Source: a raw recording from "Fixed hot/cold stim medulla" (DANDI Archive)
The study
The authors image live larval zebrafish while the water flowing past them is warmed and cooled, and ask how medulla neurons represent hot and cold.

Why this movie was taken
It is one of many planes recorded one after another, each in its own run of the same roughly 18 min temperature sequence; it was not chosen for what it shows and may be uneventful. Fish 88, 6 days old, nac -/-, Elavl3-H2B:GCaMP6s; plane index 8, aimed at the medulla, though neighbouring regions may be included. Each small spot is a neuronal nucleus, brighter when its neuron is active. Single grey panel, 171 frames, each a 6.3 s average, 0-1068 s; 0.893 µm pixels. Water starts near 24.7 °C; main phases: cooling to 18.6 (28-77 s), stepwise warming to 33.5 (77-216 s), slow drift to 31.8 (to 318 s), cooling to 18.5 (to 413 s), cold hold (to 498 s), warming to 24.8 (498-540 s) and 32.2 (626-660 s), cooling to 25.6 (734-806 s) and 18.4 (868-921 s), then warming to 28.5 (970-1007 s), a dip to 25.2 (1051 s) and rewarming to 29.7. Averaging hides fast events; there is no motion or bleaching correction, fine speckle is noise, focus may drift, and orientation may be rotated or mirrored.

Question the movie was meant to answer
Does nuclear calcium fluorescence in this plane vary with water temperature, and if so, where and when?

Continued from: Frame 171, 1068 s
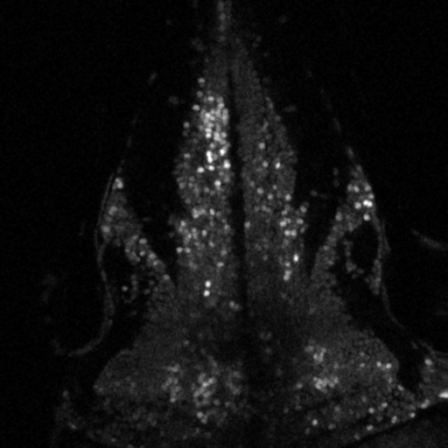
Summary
Hindbrain neurons respond to temperature change through populations with different timing. Peripheral sensory neurons probably supply the drive, and calcium entering the nuclei reports firing with a lag. Each main cooling (28-77, 318-413, 734-806 and 868-921 s) recruited neurons along both medulla margins, around the lateral cavities and in the anterior lateral hindbrain, most weakly in the third. Many then faded at nearly steady temperature, as at 415-433, 817-854 and 936-967 s, fitting adaptation or a falling-temperature signal.

Mid-medulla groups on both sides of the midline joined later. They held much of their signal 45-50 s into steady cold (465 and 967 s), though only about two in five cells kept over half their peak by 496 s, and rewarming removed the rest within about 15-30 s. Columns beside the caudal midline did roughly the opposite: they were active in warmth (163-182, 214-302, 660-735 and 1012-1030 s) and faded as cooling began.

Abrupt bursts at 126, 220, 534-540, 955, 1005 and 1056-1068 s probably reflect movement or arousal. Most came late in or just after a warming ramp, so heating may provoke them.

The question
Yes for cooling, provisionally for warmth. Nuclear fluorescence varies with temperature, most reproducibly during cooling, and two neighbouring planes of the same fish, recorded in separate runs, show the same rises. The 798 s frame shows recruitment in water still above its starting temperature, so falling temperature explains it better than absolute cold. The 465 s frame shows the mid-medulla groups persisting in steady cold. The 245 s frame shows warm-phase columns, but their strength and side vary, and one appeared at 603 s in steady 25 °C water.

The main caution is that focus follows temperature: warm and cold frames sample different depths, by roughly one step between neighbouring planes. Comparing a cell between hot and cold is therefore unsafe. Onsets and losses within matched tissue, such as cooling recruitment at 44-75 s, column loss at 741-748 s and mid-medulla fading at 974-986 s, are the strongest evidence. Swimming was not recorded.

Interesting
1. The caudal columns are often one-sided: one half surges at 220 and 666 s, the other at 603, 1030 and 1068 s. Heat may engage turning circuits. In other work, an anterior hindbrain circuit that controls swimming direction alternates slowly, with dynamics that depend on water temperature (PMC10171858); whether these cells are related is a guess. Confidence is moderate for the asymmetry, low for the cause. Recording tail movements or motor nerves alongside imaging would test it.

2. Mid-medulla neurons showed a similar, moderate signal near 25 °C after cooling from warmth (823 s) and near 21.5 °C during rewarming (986 s). They may compare temperature with recent history, or be inhibited by warming. Confidence is moderate, as arousal could contribute. Approaching the same temperatures from above and below, with long holds and focus correction, would test it.

3. Lateral-margin medulla neurons fire early and often fade before cooling ends (peaks near 63, 360 and 908 s), while mid-medulla neurons join later. This could be a relay from transient to sustained signals, or merely different thresholds. Confidence is moderate for the order, low for a connection. Faster, motion-corrected imaging with varied ramp rates, then silencing the early group, would distinguish these.

